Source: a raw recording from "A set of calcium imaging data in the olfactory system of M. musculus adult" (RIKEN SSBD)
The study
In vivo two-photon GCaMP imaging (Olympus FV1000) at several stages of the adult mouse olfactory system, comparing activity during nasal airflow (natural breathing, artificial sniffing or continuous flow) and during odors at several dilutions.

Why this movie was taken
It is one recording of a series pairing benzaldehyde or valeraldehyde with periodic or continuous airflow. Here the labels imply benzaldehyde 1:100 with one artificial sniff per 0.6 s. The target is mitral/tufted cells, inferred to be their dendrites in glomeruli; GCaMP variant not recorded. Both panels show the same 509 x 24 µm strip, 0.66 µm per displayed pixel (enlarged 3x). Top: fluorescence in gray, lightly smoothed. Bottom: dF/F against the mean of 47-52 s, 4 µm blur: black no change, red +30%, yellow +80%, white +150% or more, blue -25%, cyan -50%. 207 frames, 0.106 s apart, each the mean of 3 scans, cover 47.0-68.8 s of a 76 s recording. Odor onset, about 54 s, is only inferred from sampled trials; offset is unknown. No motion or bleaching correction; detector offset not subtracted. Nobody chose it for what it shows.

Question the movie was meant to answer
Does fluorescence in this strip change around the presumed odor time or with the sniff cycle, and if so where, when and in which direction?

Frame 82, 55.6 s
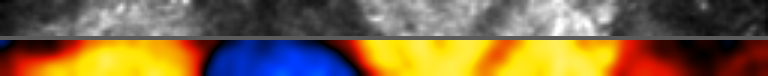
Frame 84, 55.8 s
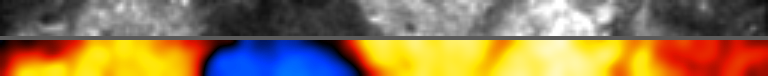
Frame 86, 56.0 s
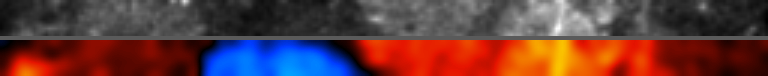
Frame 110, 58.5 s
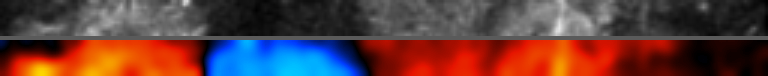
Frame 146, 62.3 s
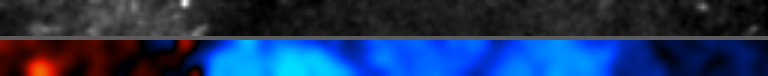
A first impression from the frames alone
The strongest airflow follower becomes the most suppressed stretch and does not recover. Seen: this stretch swung about ±20% per sniff before odor, then fell from about 55.2 s, lost nearly all its rhythm and stayed near -40% to the end, long after its neighbours quietened. The final level is about 20 points below its earlier troughs, so more than the sniff-evoked part is missing. Established: odors can excite some mitral/tufted glomeruli and suppress others. Inference: benzaldehyde may silence mechanosensitive or tonic activity of these sensory axons, perhaps by acting on their receptor, or recruit very long-lasting inhibition.

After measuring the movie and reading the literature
One odor burst, then a silenced airflow-following glomerulus
In one imaged strip of a mouse's smell centre, the spot that followed puffs of clean air most strongly gave one brief response to benzaldehyde, then dimmed to near its floor and almost ignored odor and air until about eight seconds after the last odor puff, in all four benzaldehyde trials; the two trials with steady airflow show it starting to come back.

The cause of this silence is untested: it needs axon or glutamate imaging, a dose series and inhibition block, none of which is in the data. The silence itself is seen.

Mitral and tufted cells send dendrites into glomeruli, each served by one sensory neuron type. Many glomeruli pulse with air alone. Here the stretch at about 140-235 µm contains the strongest follower: tuft C pulses at 0.216, its neighbours at 0.163 or less. Benzaldehyde takes it to -0.41, twenty points below its troughs. From 64 to 68.8 s its sniff amplitude is 0.0024, at or just above noise, while neighbours pulse at 0.03-0.11. Air was still flowing.

Five other movies show the same field. Suppression to a flat low level occurs in 4 of 4 benzaldehyde trials and 0 of 2 valeraldehyde trials, where rhythm persists and the mean dips by 0.07-0.10. Loss of an air rhythm is testable only in the 2 periodic benzaldehyde trials, and holds in both. All this is one stretch, probably in one mouse. Static spots do not fade, though they brighten a little in movie 98, and motion was not quantified. Averaging and blur cannot make a drop specific to odor and place.

The other trials add three things. Excitation comes first, in 4 of 4: +0.65 to +0.70 on the first puff under continuous flow, and +0.36 to +0.46 above the rhythm in periodic trials. Small ripples (0.011-0.020) remain during odor. Periodic and continuous trials end at similar brightness from different baselines, suggesting lost tonic activity, if display black is equal across movies. And the stretch recovers: half-way at 68.6-68.7 s in 2 of 2 continuous trials, about eight seconds after the last puff peak and two to five after its neighbours. The periodic clips, 2 of 2, end before recovery; the excerpt makes it look permanent.

Two causes remain nearly equal. Overdriven sensory axons (45%) would remove odor, air and tonic drive together; mutant sensory neurons do this, but neurons with OMP resisted it. Postsynaptic inhibition (43%) is the established cause of much mitral/tufted suppression. Neighbours also dip to -0.3 after benzaldehyde, and A shows a burst then dip to valeraldehyde in 2 of 2 trials, so related suppression is not unique. Early onset of C, under one frame, settles nothing. Direct receptor inhibition, the reader's leading idea, fits poorly with the opening response.

Nearest opened paper is PMC11908152, where suppressed mitral/tufted glomeruli are common. What is left is the near-total, late-recovering loss of air rhythm after one response. Two unread papers, Iwata 2017 and Lecoq 2009, could already contain it.

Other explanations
1. Circuit inhibition of mitral/tufted cells (about 43%, not separable from the preferred reading).
For: established for dendritic GCaMP decreases, which survived GABA-B block and ended with APV+NBQX (PMC8578712); D and E also dip; models predict strong inhibition of high-affinity glomeruli (PMC11908152).
Against: silence outlasts three visible neighbours by 2-5 s in 2 of 2 continuous trials, but unseen glomeruli and interneurons could sustain it.

2. Benzaldehyde directly inhibits this receptor or its mechanosensitivity, the reader's leading idea (about 7%).
For: seen with benzaldehyde and not valeraldehyde.
Against: first-puff excitation in 4 of 4 trials.

3. Focus, motion, bleaching or offset producing the drop (about 2%).
For: static spots brighten somewhat in 98; motion unquantified; offset unsubtracted.
Against: 4 of 4 benzaldehyde and 0 of 2 valeraldehyde trials; confined to one stretch.

4. Indicator decay alone (about 2%).
Against: goes below baseline and loses rhythm.

5. Airflow change (about 1%).
Against: neighbours pulse at 64-68.8 s in 2 of 2 periodic trials.

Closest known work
Nearest opened: PMC11908152, two-photon mitral/tufted glomeruli, awake mice, benzaldehyde among odors. Same: excited and suppressed glomeruli in one field; 125 purely suppressed glomerulus-odor cases; model in which sensitive glomeruli are most inhibited. Left as new: near-total loss of a strong air-driven rhythm after one brief response, and lateness of recovery (about 8 s after the last puff), in one field. I read passages, not the whole paper.

PMC8578712 (opened): dendritic suppression persists under GABA-B block and ends with APV+NBQX. Differs: pharmacology, no long airflow silence in passages read; supports the circuit rival.

PMC7198493 (opened): OMP-null sensory neurons burst then go silent to odor and mechanical stimuli. Differs: mutant receptor neurons.

PMC13116878 (opened): tonic and airflow-driven basal activity in glomeruli. Differs: no burst-then-silence in passages read.

PMC6597857 (opened): inhalation-linked suppression, also to clean air; rare at 0.25 Hz.

PMC5890244 (opened): strongest ligand gives an early transient in sister mitral/tufted cells; diverse responses follow, not uniform silence.

PMC7335155 (opened): antagonism in sensory neurons, with mixtures.

PMC3610170 (opened): habituation over sniffs.

PMC8369031 (opened): review naming Lecoq et al. 2009 as an exception to monotonic sensory dose relations.

Not opened: Lecoq et al. 2009, PMC6666444 (tried), by title the closest sensory precedent; Iwata et al. 2017. Either could already report this.

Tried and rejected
- 'Does not recover': rejected as general; true only to the clip's end in 2 of 2 periodic trials, while 2 of 2 continuous trials recover. The excerpt (47-68.8 of 76 s) creates the impression.
- Pure suppression: rejected, excitation first in 4 of 4 benzaldehyde trials.
- Complete silence: narrowed. Ripples of 0.011-0.020 remain during odor, and 2 of 4 tuft-trials are just above noise afterwards.
- -0.4 as a biological depth: not usable, offset unsubtracted and near floor. It is not color clipping, which sets in at -0.5.
- Onset order as proof of sensitivity: rejected, below one frame.
- Averaging or blur as the cause: 3-scan averaging and 4 µm blur soften timing and edges and could mix two tufts or neighbour light, but cannot make a below-baseline drop specific to odor and place. The single imaging plane leaves the depth of the sources unknown.
- Airflow stop or gross bleaching: rejected.
- Motion: not quantified, since the a check output was truncated, as were the absolute levels for the valeraldehyde movies.
- A check failed on a syntax error and was repeated as a check.

